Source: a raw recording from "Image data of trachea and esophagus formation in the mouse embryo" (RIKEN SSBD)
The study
The authors examine smooth muscle and Wnt5a-Ror2 signalling in the developing mouse trachea. One assay films embryonic airway explants (dissected at E11.5 or E12.5, cultured 24 h on a membrane with 8 µm pores) for spontaneous tissue movement.

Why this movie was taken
Apparently as a wild-type recording for that assay. This is inferred: the archive calls it an epithelial sphere and smooth muscle co-culture imaged hourly, but images and file tags fit the explant assay. Left: single-plane image in grey, probably transmitted light, no fluorescent marker. Right: computed change map, not fluorescence: absolute fractional difference of each smoothed frame from the median of the surrounding 41 frames; brighter means more change, so slow change is suppressed. Small dark rings are probably filter pores, not cells. Excerpt: 230 consecutive frames (241-470 of 1,201). Interval not recorded: probably 1 s, possibly 0.5 s. Pixel size unknown, roughly 1-1.5 µm if the rings are 8 µm pores. Fixed contrast, reduced size, drift not corrected; orientation unknown; no stimulus recorded. Not chosen for its content; it may be uneventful.

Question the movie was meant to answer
Does the wild-type tissue move or change shape during the recording, and if so where, when and how, as distinct from whole-field drift or focus change?

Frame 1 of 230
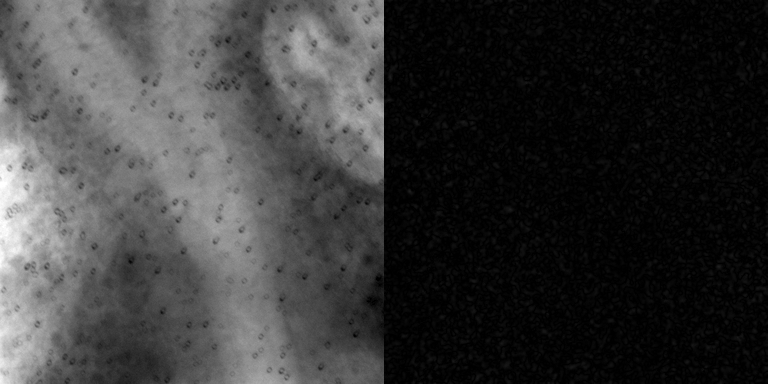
The explant is a piece of embryonic mouse airway: an epithelial tube wrapped in mesenchyme, some of which is differentiating into smooth muscle. From other work, this muscle forms bands running around the tube, across the dorsal side of the trachea and encircling the bronchi, and it contracts spontaneously well before birth. Calcium rises in the muscle cells, often spreading between them as a wave, and activates myosin; the tube narrows, luminal fluid is pushed along, and the tissue relaxes again over seconds to tens of seconds. Wnt5a-Ror2 signalling helps orient these cells and shape the trachea, so a wild-type recording gives the baseline for whether the muscle contracts and how it deforms the wall.

Here a pale, forked band between darker, thicker flanks is probably the airway at a branch point, its lumen and thin epithelium passing more light than the surrounding mesenchyme. The separate pale lobe beside it could be another airway segment or a gap at the tissue edge. No stain identifies muscle.

The tissue is quiet now: the change map holds only faint, scattered speckle, with no coherent signal along the airway walls. That argues against a rapid contraction at this moment, but not against steady muscle tone or slow growth, which the map would miss.

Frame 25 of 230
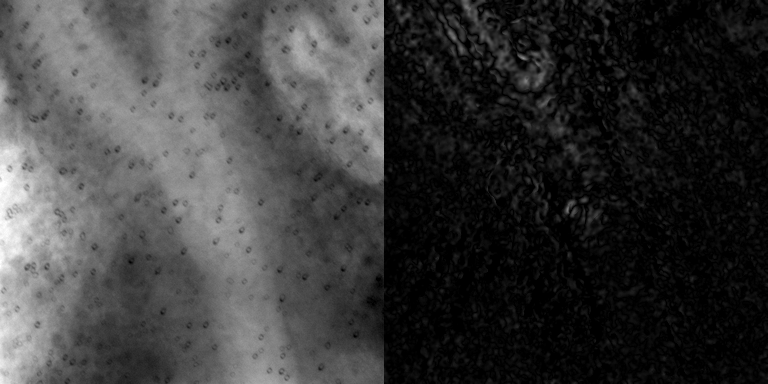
The airway is starting a contraction around its fork. In the grey image the walls are still through frame 24, then move together at frame 25, so the onset falls within one frame, about 0.5-1 s. At this frame the inner wall of one arm has gone roughly a fifth to a quarter of the way it will move, the upper stem slightly less and the lower stem least. The change map agrees: it follows that arm to the notch and continues into the upper stem, ending in a second focus partway down. Faint signal at frames 20-24, mostly along the neighbouring lobe, comes with no wall movement and should not be counted as an early phase. The filter pores hold their places, so this is local tissue motion rather than drift or refocusing of the whole field.

The abruptness rules out growth or cell migration and fits smooth muscle shortening after a calcium rise; in other fetal airways a calcium wave in the muscle immediately precedes each contraction (PMC3840017). Neither muscle nor calcium is labelled here, and luminal fluid moved by a contraction outside the field could contribute. The grey image shows the wall only beginning to close in.

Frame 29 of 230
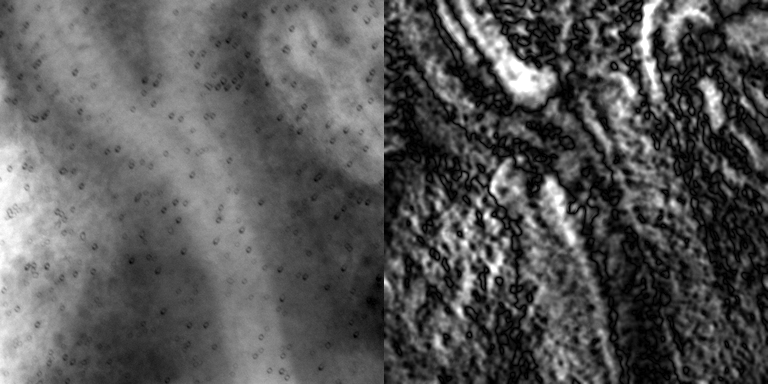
The airway wall is now contracting along much of the visible tree, near its peak. The upper stem just below the fork has narrowed by about a sixth as both flanks close in, while the lower stem has narrowed by well under a tenth. The strongest change, along the inner wall of one arm, has a partly different cause: the mesenchymal wedge in the notch broadens and is drawn toward the fork, and it pushes that arm sideways more than it closes it, because the arm's outer wall shifts the same way. Tissue on both sides of the stem also moves in toward the fork, which favours active shortening there; fluid forced in from elsewhere should widen the lumen instead. The pores stay in place.

Wrapping smooth muscle, pulling through myosin, is the probable driver. Closure took about two frames after the first movement at frame 25: the arm and notch are almost fully displaced by 26, the stem and neighbouring lobe by 27. That is a lag of only a fraction of a frame, so muscle over the whole field was switched on nearly together. The arm is already just past its peak at frame 29 while the stem still holds.

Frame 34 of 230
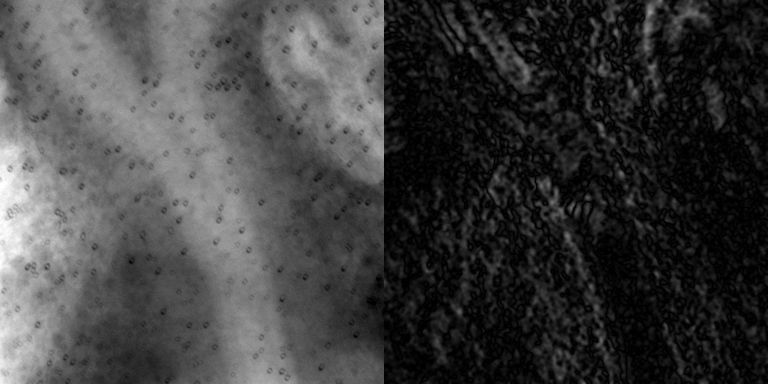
The airway is relaxing, and the fork lets go first. The arm and notch fall to half their peak displacement near frame 30 and the upper stem about 1.5-3.5 frames later, while the lower stem trails further. Release therefore runs down the tree from the fork over a few frames, roughly 1-4 s, although closure was nearly simultaneous. By frame 34 the mesenchymal wedge in the notch has thinned and the pale lumen has widened again, but the walls are not yet home: the arm keeps about a quarter of its displacement and the upper stem just under half.

Probably the muscle cells are clearing calcium and myosin is being switched off, letting stretched mesenchyme and luminal fluid pressure reopen the tube. Earlier release at the fork could mean its muscle was active for a shorter time, or that its tissue recoils more stiffly; fluid leaving the fork could also hold the stem back. Reversal within seconds argues against growth or one-way drift, and the pores stay in place. The change map fades faster than the wall recovers, because its running median follows the slowly returning tissue.

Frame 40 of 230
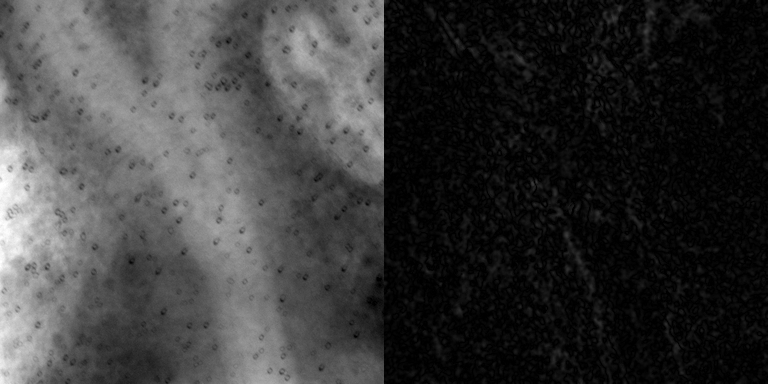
The airway is in the slow part of its relaxation. The wall has stopped moving quickly but is still creeping outward: from frame 34 to 40, about 3-6 s, the upper stem goes from just under half of its peak displacement to a little over a quarter, and the arm from a quarter to about a tenth. The change map shows only a faint remnant, chiefly along one stem wall, because its running median absorbs most of such slow motion.

A quick release followed by a slow tail fits muscle in which most force is lost as myosin switches off, after which the stretched, viscous mesenchyme and refilling lumen creep back; a little remaining muscle tone would look the same. The walls approach their resting position from the narrowed side without overshooting. The fast part of the episode, closure and main release, took about 10 frames, roughly 5-10 s, consistent with one contraction-relaxation cycle. Whether it repeats remains open.

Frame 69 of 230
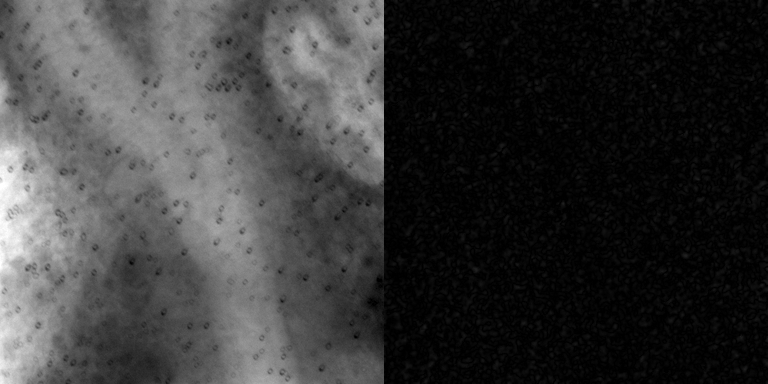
The airway finishes its slow reopening and comes to rest. The change map loses the last wall signal by about frame 45, but the grey image shows the upper stem still holding about a fifth of its peak displacement then, and only a few percent by frames 60-69. The return slows smoothly, with a time constant of about 12-16 frames, roughly 6-16 s. The wall is therefore almost back at its resting place now, without overshoot.

Such a tail is expected when muscle force has gone and viscous mesenchyme and luminal fluid settle, although slowly falling muscle tone could give the same curve. A brief field-wide flicker at frame 54, over pores and tissue alike, is a tiny shift of the preparation.

In other work, fetal airway muscle contracts in phases separated by pauses, while cells clear calcium, refill their stores and recover excitability. That is probably happening here, but calcium is not measured. Only another squeeze would show a rhythm.

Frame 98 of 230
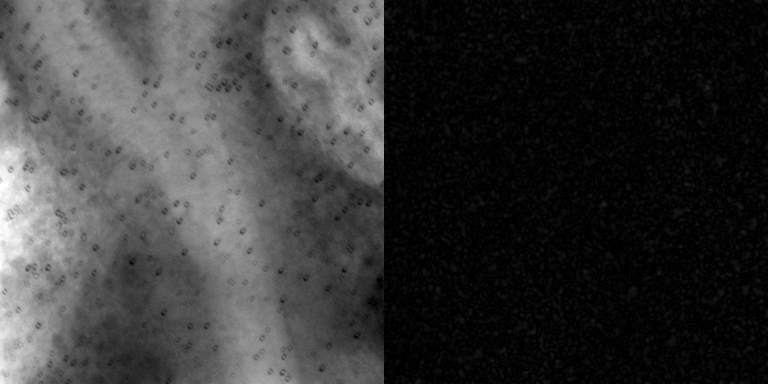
The airway is at rest. The slow reopening has faded out: from about frame 75-80 to 98 the arms, notch and stem hold a steady width, and no movement gathers along any wall. Only the neighbouring lobe may still be settling by a very small amount. The lumen is back to within a percent or two of its width before the squeeze, so the contraction has left no obvious lasting narrowing. If this muscle is rhythmic, much of its cycle is spent recoiling slowly and then waiting. Probably the muscle cells are keeping calcium below the level that triggers a shared contraction, but nothing here measures it.

Two brief rises, at frame 73 and at frames 88-90, are not contractions: fine speckle brightens across the whole field, over pores and tissue alike, and fades within a frame or two, as expected from a tiny shift of the stage or focus. They offer a useful contrast, because the earlier squeeze followed the airway walls and lasted many frames, which supports reading it as tissue movement.

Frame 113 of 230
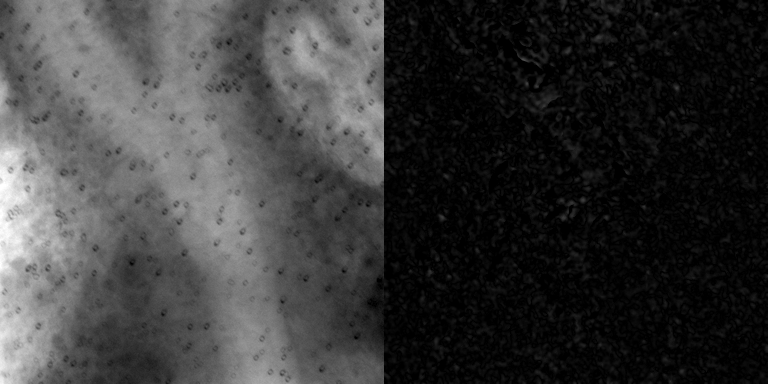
The airway is starting a second contraction at the fork. The walls are still through frame 112, then at 113 the wall beside the notch has moved by about a tenth of its displacement in the first squeeze, with a fainter, broken trail down the upper stem to a focus partway along it. These are the sites that were most visible at the start of the first squeeze, suggesting that part of the tree moves first or most strongly, perhaps because its muscle is more excitable or its wall yields more easily. The pale lumen has hardly narrowed, so a full squeeze is not yet established.

The two onsets, at frames 25 and 113, lie 88 frames apart, roughly 44-88 s. Calcium has probably begun to rise again in the muscle, but fluid pushed from elsewhere could also move the wall.

Before this, the speckle at frame 103 spans the field and largely fades by 105, fitting a small stage shift. Faint lines along the neighbouring lobe up to frame 112 come with no movement of the walls in the grey image, so they are not an early contraction.

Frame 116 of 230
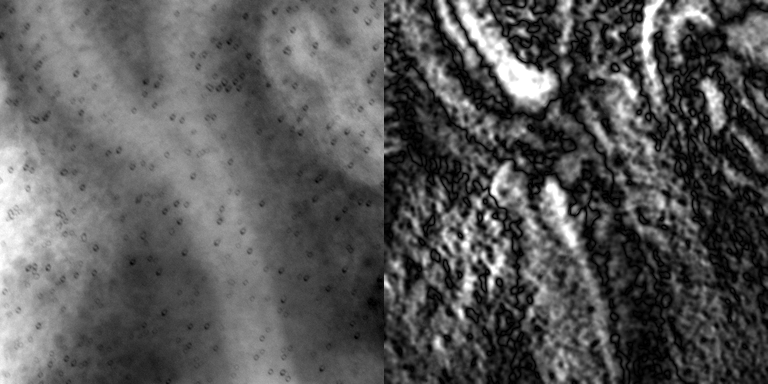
The airway squeezes a second time, so the contraction recurs. The pale lumen around the fork visibly narrows between frames 113 and 115, as the wedge of mesenchyme in the notch broadens and the flank beside the upper stem presses inward. The notch and adjoining arm wall lead at frame 114. The stem flank and neighbouring lobe strengthen by 115, and the pattern then holds at 116. Almost the same places moved in the first squeeze, in a similar order, and the matching steps lie about 88 frames apart, roughly 45-90 s.

Most of the closure takes two frames, about 1-2 s, if none were dropped. Such speed over a wide region suggests muscle cells activated nearly together, probably by calcium spreading between coupled cells, though fluid displaced from elsewhere could contribute. The wider mesenchyme probably moves with the wall; slight defocus may add to its texture, but the pores keep their positions. Two events suggest a rhythm without yet proving it regular.

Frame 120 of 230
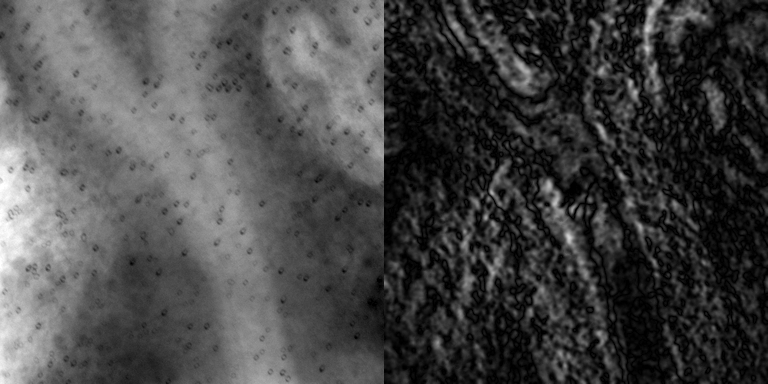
The airway relaxes from its second squeeze, so contraction and release have now both recurred. The narrowed state holds only briefly, to about frame 117, and again the fork lets go first: the arm and notch reach half of their peak displacement near frame 118, the upper stem only at about 120-121, and the lower stem is still mostly narrowed at 120. Release therefore passes down the tree over a few frames, in the same order as in the first cycle and at the same delay after onset. Meanwhile the mesenchymal wedge in the notch thins and the pale lumen begins to reopen around the fork.

Muscle cells are probably clearing calcium and switching off myosin while stretched tissue and luminal pressure push the wall back. Because closure spans the field within a fraction of a frame, the staggered release is more likely to reflect local differences in how long the muscle stays active or how stiffly the wall recoils than a slow trigger travelling along the tube, though fluid redistributing from fork to stem could also delay the stem. Release is clearly slower than the roughly two-frame closure, as expected if force decays gradually.

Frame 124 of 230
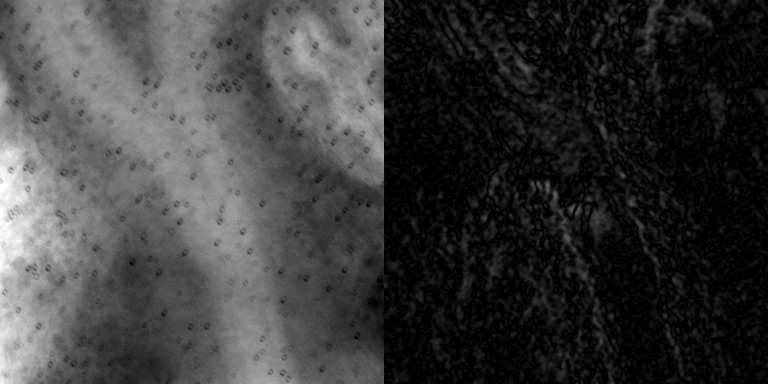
The airway keeps reopening after its second squeeze. Over frames 120-124, about 2-4 s, the upper stem recovers from more than half to about a third of its peak displacement, and the arm, which released earlier, is down to about a fifth. The change map sinks smoothly toward background, faster than the wall itself returns. The motion slows without rebounding, as expected when the last active myosin switches off and viscous mesenchyme settles.

The broad texture in the mesenchyme and the signal at the notch and neighbouring lobe drop markedly, leaving both stem walls as the clearest traces. That agrees with the stem relaxing after the fork.

Fine parallel stripes persist across the upper stem, just below the fork. They could be small folds in the epithelium flattening out or slight movement of muscle bundles, but without a marker neither can be identified, and the grey image does not resolve a matching structure.

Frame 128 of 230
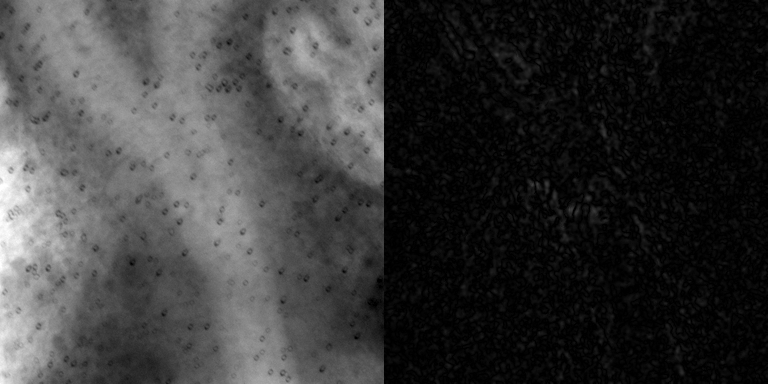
The airway goes on settling after its second squeeze, now slowly. Over frames 124-128, about 2-4 s, the walls creep outward from roughly a fifth to a third of their peak displacement to about a sixth to a fifth, while the change map sinks close to background. The wall stood at a similar point near frame 40, also about 88 frames earlier, so the two cycles relax on a similar schedule, as expected if the same muscle shuts off and the same tissue recoils each time.

The last clear trace is the set of short stripes across the upper stem, which fades in place without travelling. The tissue there recovers about a frame later than the flank beside it in this cycle, perhaps because epithelial folds or muscle bundles are still settling. The stem wall traces flicker from one side to the other at frames 126-127, when the whole preparation shifts slightly sideways, so that alternation says nothing about either wall's muscle.

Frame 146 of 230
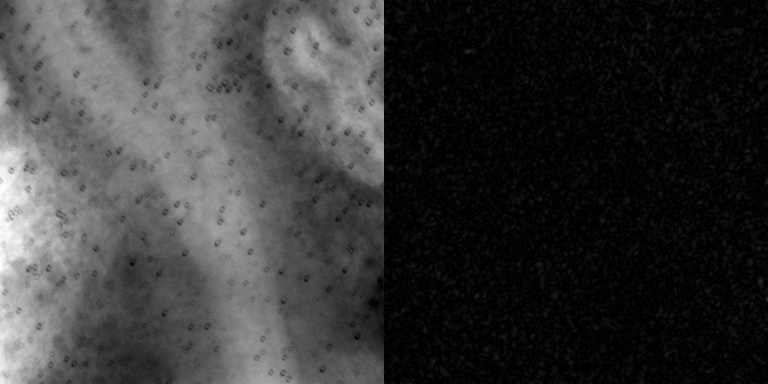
The airway is completing its second cycle. The change map loses the last trace, the short stripes across the upper stem, between frames 131 and 137, but the walls are still creeping home: the grey image shows about a tenth to a seventh of the peak displacement left near frame 134 and only a few percent by 146. The slow return has the same time constant as after the first squeeze, about 13-14 frames, roughly 7-14 s. Fading of the stripes in place supports fine wall structure settling with the tissue rather than material flowing along the lumen. The lumen is close to its width before the squeeze, so neither contraction has left an obvious lasting narrowing.

The muscle is probably in a refractory or recovery phase, with cytosolic calcium low and stores refilling, though a pacemaker outside the field could set the interval instead. If the spacing repeats, the next squeeze should begin near frame 200.

Speckle rises briefly at frames 134, 138 and 140, across tissue without following the walls, so it is more likely a small stage shift than contraction.

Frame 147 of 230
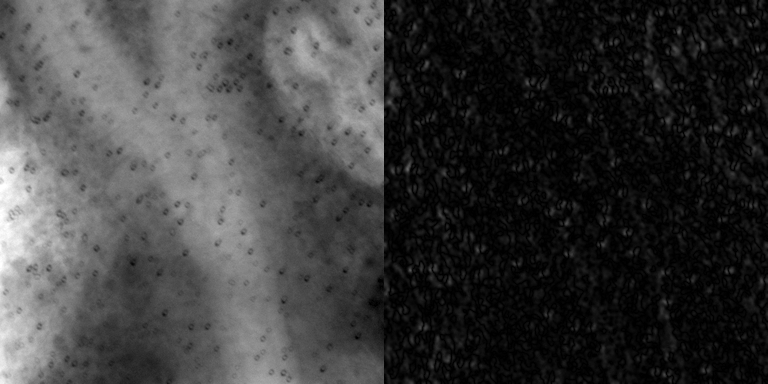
The airway remains at rest, and the sudden change at frame 147 is probably not muscle activity. It appears within one frame across the whole field, with paired marks at many filter pores. Those pores cannot contract, so the filter and explant have most likely shifted together by a tiny, mainly sideways step. Faint traces along the lower stem wall and beside the neighbouring lobe fit the same cause, since any edge lying across the shift changes brightness.

The arms, notch and stem keep their shape, and the pale lumen does not narrow. In both squeezes, by contrast, the signal concentrated at the notch and airway walls. A very weak twitch hidden beneath the shift cannot be excluded, but nothing here calls for one. The muscle is probably still recovering, with calcium below the level for a shared contraction; this jolt should not be counted as a third cycle.

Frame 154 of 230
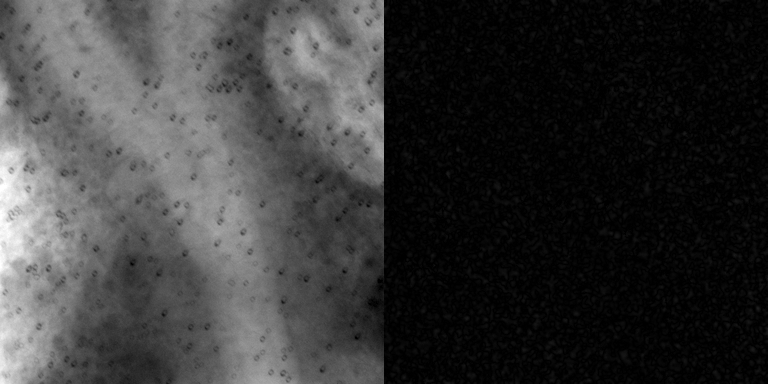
The airway stays at rest while the whole preparation settles from the jolt. The disturbance lasts through frame 149 and is gone by 151, about 1-2 s later, and its direction changes: the paired marks at the pores lie mainly side by side at frame 147, turn at 148, then turn back at 149. Muscle pulling on the wall should deform the fork and draw the flanks inward, but the arms, notch and stem keep their shape. The line beside the neighbouring lobe at frame 148 fades with the pore marks, so it too is probably an edge carried by the shift.

I would correct my word "step": the signal returns to background within a few frames, so this was a brief wobble with little lasting displacement. A fainter field-wide flicker at frame 153 is likewise gone at 154.

The muscle therefore shows no response to the jolt so far, and is probably still recovering between squeezes.

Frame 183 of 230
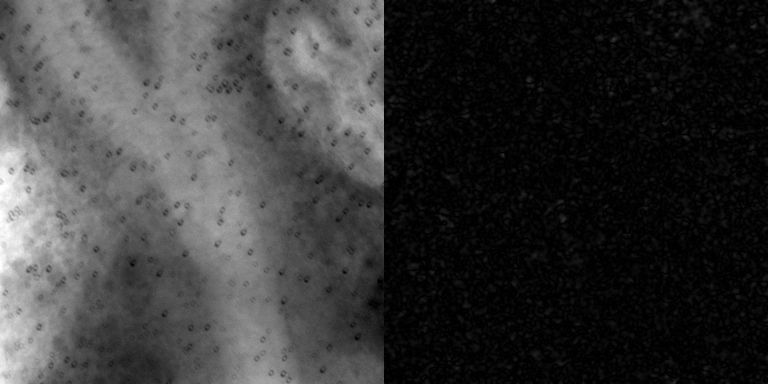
The airway stays at rest, still inside the pause expected if the two squeezes belong to a rhythm. From frame 154 to 183, about 15-30 s, the last slow reopening dies away, the arms, notch and stem keep their width, and no change gathers along the walls as it did in a squeeze. About 70 frames have passed since the second onset, against 88 between the first two, so the absence of a third squeeze does not yet count against a repeating cycle.

The preparation is shaken twice more. Frames 157-159 bring a weak field-wide flicker, and frames 179-181 a wobble nearly as strong as the one at 147-149: paired marks appear at the pores and at every tissue edge, turn direction from frame to frame, and are gone by 182, leaving weak speckle at 183. The pores and tissue shift together by a fraction of a pore's width, and the airway wall does not deform. Neither event is a contraction.

Stretch can excite smooth muscle in other preparations, but more than 30 frames after the first jolt no squeeze has followed. Either these wobbles barely strain the wall, or the muscle is still recovering; calcium, which could separate these, is not measured.

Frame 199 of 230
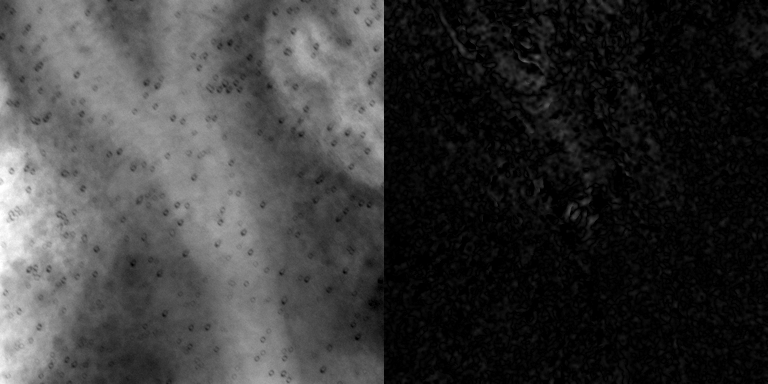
The airway is beginning a third contraction, close to the frame-200 onset expected from the first two. The walls are still through frame 198; faint patchy signal in the change map over the preceding frames comes with no wall movement. At 199 they start together: the inner wall of one arm moves by about a fifth of its usual displacement, the upper stem by about a tenth, and the lower stem least. The map traces this along the arm, around the notch and down the upper stem to the short stripes that were last to settle after the second squeeze. The pores stay near background, unlike in the field-wide jolts.

The pale lumen has not clearly narrowed, so the squeeze is only starting. Onset comes 86 frames after the second, roughly 43-86 s, and the jolts at frames 147-149 and 179-181 have not obviously shifted the timing. Such regular spacing favours a pacemaker, probably muscle cells that refill calcium stores and then fire together. In other fetal lungs peristalsis starts in pacemaker regions of the proximal airway (PMC3840017), which may lie inside or outside this field. The return of movement at the notch and upper stem supports a preferred site of early deformation, through greater excitability or a softer wall.

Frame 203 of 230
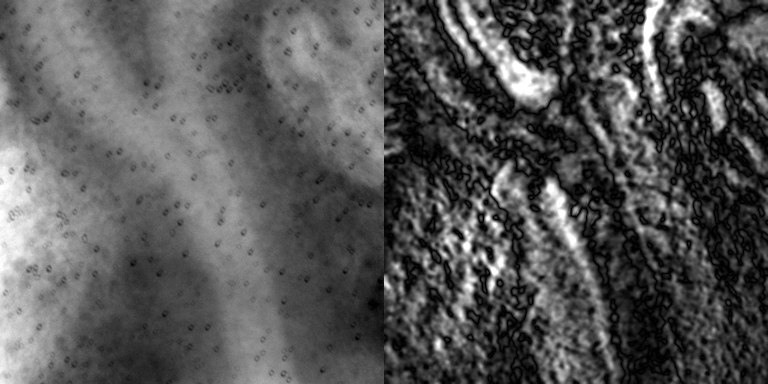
The airway squeezes a third time, confirming that its contraction recurs. Between frames 199 and 201 the mesenchymal wedge in the notch broadens, the flank beside the upper stem presses inward, and the pale lumen narrows around the fork. The pores hold their places, so the tissue is deforming over a still filter. Most of the movement appears in one frame, about 0.5-1 s, if none were dropped.

The notch and adjoining arm are already strong at frame 200, while the stem flank and neighbouring lobe strengthen by 201. This fork-first order, also seen in the second squeeze, could reflect calcium spreading between muscle cells, or the fork pulling on tissue farther away. By 203 the notch signal eases slightly while the stem flank stays strong, so release may be starting at the fork.

Closures about 88 and 86 frames apart support a regular rhythm, probably from a pacemaker within the muscle; Wnt5a-Ror2 signalling is not tested by this wild-type recording.

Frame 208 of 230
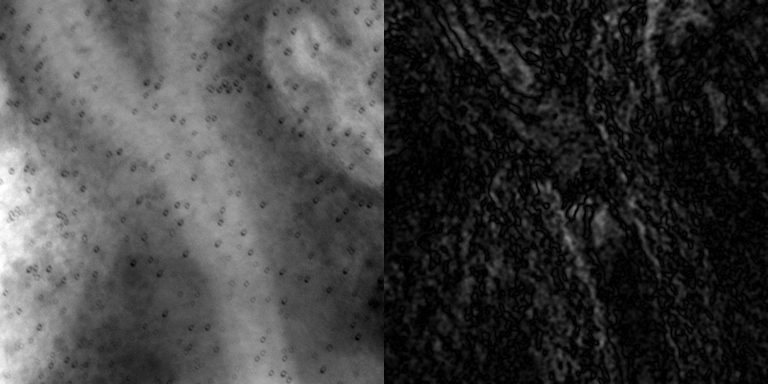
The airway relaxes from its third squeeze, so closure is again followed by prompt release. Between frames 203 and 208, about 2.5-5 s, the mesenchymal wedge in the notch thins, the flank beside the upper stem draws back, and the pale lumen reopens around the fork. At 208 the arm keeps about a quarter of its peak displacement and the upper stem about two fifths, so reopening is well advanced but not complete.

Release starts at the fork for the third time: the arm falls to half of its peak near frame 204, the upper stem at about 206-207, and the lower stem later still. A small shift and blur of the whole preparation at frame 204 disturbs that one frame, but the order matches the first two cycles. The fork muscle is probably active for a shorter time, or its tissue recoils more stiffly, than the stem.

The short stripes across the upper stem persist again, probably the same folds or muscle bundles settling late; they lag the flank beside them by one to two frames. A faint patch beside them emerges as the rest fades, so that spot may still be moving, perhaps as fluid refills the lumen. Calcium is presumably being cleared, unmeasured here.

